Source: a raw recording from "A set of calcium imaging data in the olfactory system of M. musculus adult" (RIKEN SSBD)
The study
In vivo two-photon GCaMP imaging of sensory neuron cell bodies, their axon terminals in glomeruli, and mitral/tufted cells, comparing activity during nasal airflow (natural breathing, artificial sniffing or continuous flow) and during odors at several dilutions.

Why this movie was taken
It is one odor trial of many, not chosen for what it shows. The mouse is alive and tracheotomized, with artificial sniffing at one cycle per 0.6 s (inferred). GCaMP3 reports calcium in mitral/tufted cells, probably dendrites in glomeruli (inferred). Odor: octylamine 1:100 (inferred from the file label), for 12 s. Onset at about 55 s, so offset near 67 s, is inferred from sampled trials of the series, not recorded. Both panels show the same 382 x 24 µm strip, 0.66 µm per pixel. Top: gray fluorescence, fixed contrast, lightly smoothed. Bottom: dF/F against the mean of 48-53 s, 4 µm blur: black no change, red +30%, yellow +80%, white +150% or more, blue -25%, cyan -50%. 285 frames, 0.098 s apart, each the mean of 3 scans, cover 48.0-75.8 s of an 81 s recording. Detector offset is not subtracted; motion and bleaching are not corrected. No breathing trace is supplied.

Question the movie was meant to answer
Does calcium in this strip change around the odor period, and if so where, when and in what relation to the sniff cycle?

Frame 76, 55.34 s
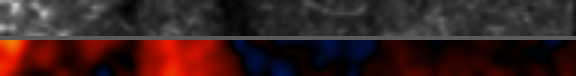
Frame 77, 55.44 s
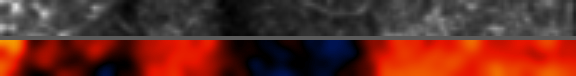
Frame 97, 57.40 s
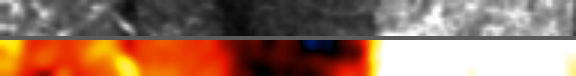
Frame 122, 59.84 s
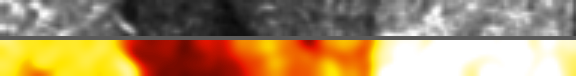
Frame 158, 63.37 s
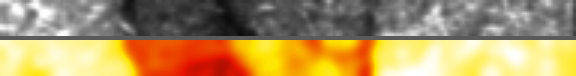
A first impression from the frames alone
A glomerulus-like compartment responds weakly to odor and about twice as strongly after it, as if tuned to low concentration. Seen: tufts here rise weakly at 55.15 s and to about +25-30% at 55.34-55.44 s. They waver around +15 to +58% during odor, then climb to about +80% by 68.46 s and stay between +60 and +94% to the end, with no clear sniff beat. Known: some mitral/tufted cells fire to drops in concentration, and local inhibition can shape off responses. Inference: besides rebound, the compartment may have non-monotonic concentration tuning. A high-affinity input could be engaged as odor builds and again as sticky octylamine washes out, with feedforward or lateral inhibition holding it down at full strength. That would explain an off response lasting over seven seconds, which simple rebound or GCaMP3 decay explains poorly. The early lead was not reproduced in the two repeats, which weakens the onset half of the idea.

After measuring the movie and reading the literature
One glomerulus-like patch brightens most after odor ends
In three of three trials in one patch of mouse olfactory bulb, a glomerulus-like area glows weakly during about twelve seconds of octylamine and roughly twice as brightly for at least seven seconds afterwards, for reasons these movies cannot settle.

What could not be tested comes first. There was no blank, other dilution, odor trace, breathing trace or sensory-terminal movie for this field, so the cause of the signal is open, and odor offset near 67 s is itself inferred.

What is seen: in one glomerulus-like compartment of mouse olfactory bulb, calcium signal rises modestly during octylamine and is about twice as high afterwards, until the clip ends. This holds in 3 of 3 trials: late-odor dF/F of 0.41, 0.31 and 0.46 against 0.74-0.79, 0.54-0.71 and 0.67-0.86 after. A distinct step at offset is present in 2 of 3; in trial 3, changes as large occur at other times. The same bright structures carry both signals, and motion is negligible. Scattered light cannot make the late rise but may supply about half of the weak odor response. Averaging, blur and display scaling do not explain it, since it is in the gray panel as well. A small curved process and a bright spot in other compartments are also brighter after odor in 3 of 3 trials, so the effect is not unique to this compartment.

The reader's explanation was tuning to low concentration, revealed as sticky odor washes out. It predicts a matching response as odor builds up, seen in 1 of 3 trials. It also predicts drive carried by each inhalation. After odor, neighbours beat with the sniff at 16 to 21 times spectral background, this compartment at 3.0, 0.5 and 1.0. Artificial beats added to its trace show that a neighbour-like beat would have been detected in all three trials, but in the main movie a beat near 5% could be hidden. The signal does not decline in trials 2 and 3. The idea is unsupported, though not excluded: neighbours do keep an enlarged beat, as residual octylamine would produce, and a saturated input might lose its beat.

I prefer a sustained OFF response, at about 50%. My earlier support from opposite variation with the strongest neighbour does not survive detrending. Release of inhibition is therefore a conjecture from the literature, not a result here. A general post-odor state is the main alternative.

The nearest paper opened reports mitral/tufted glomeruli with OFF activity lasting seconds, and suggests release of inhibition. Offset responses, non-monotonic concentration tuning and responses to falling concentration are also in print. The source paper was not found; the file label suggests Figure 5 or S5 may plot these trials. What remains new is small: one OFF compartment, in one field, without a neighbour-size sniff beat. A dilution series with a photoionization trace and sensory-terminal imaging would decide.

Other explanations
1. Tuning to residual low octylamine (reader's idea), about 15%. For: neighbours keep a sniff beat about 1.6-5.5 times pre-odor amplitude after odor and Left and Right climb again; the loop and spot that also brighten after odor do beat with the sniff; such tuning is established in M/T glomeruli. Against: early lead in 1 of 3; C lacks a neighbour-size beat; no decline as odor clears in trials 2 and 3 (slopes +0.07, +0.10 per s; main -0.035). Not excluded: a saturated or adapted input could lose its beat.
2. General post-odor state, gain or sensory after-activity, about 20%. For: every compartment ends above baseline (decoded 0.31-0.86, 73-75.8 s), and two other structures are also higher after odor. Against: Left, Mid and Right as wholes are lower after than during.
3. Slow spontaneous activity of C, about 10%. For: trial 3 steps are as large at other times. Against: higher level after odor in 3 of 3.
4. Motion, focus, scatter, display, about 5%. Shift at most 0.4 px; gap light equal during and after odor. No focus control exists.

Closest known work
Nearest: PMC13066794 (opened by passages). Mouse M/T glomerular calcium imaging; OFF activity anticorrelated with ON, lasting seconds, which its authors suggest may come from release of inhibition; odor timing verified by PID. Same: long glomerular OFF activity. Differs: GCaMP6f, other odors, population analysis. Left as new here: only that one OFF compartment lacks a neighbour-size sniff beat under artificial sniffing.
PMC3578271 (opened): OFF responses in 2% of 91 responding glomerular regions, 3% of the cells' responses; OFF cells described as transient; juxtaglomerular labelling.
PMC11908152 (opened): nearly half of M/T glomeruli rise then fall with concentration, explained by lateral inhibition; across dilutions, not an odor tail.
PMC6397952 (opened): some M/T cells respond to concentration decrements between inhalations; spiking.
Patterson, Lagier and Carleton 2013 (odor afterimage): cited in PMC13066794; searched for, not opened.

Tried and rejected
Anticorrelation with neighbours as evidence for inhibition: withdrawn, it vanishes or changes sign after detrending. 'Only C is brighter after odor': withdrawn. Offset step unique in time: fails in trial 3. Motion: at most 0.4 px. Repeated frames, saturation: none that matter. Different tufts for on and post: rejected, map correlation 0.88-0.95. Scatter as cause of the late rise: rejected; as part of the on response: retained. Averaging of 3 scans: leaves about 6 frames per sniff, and the same frames show the beat in neighbours. The 4 µm blur and fixed colour map do not explain the rise, since it appears in the gray panel too. The excerpt stops at 75.8 s of 81 s, so the end of the response is unseen.

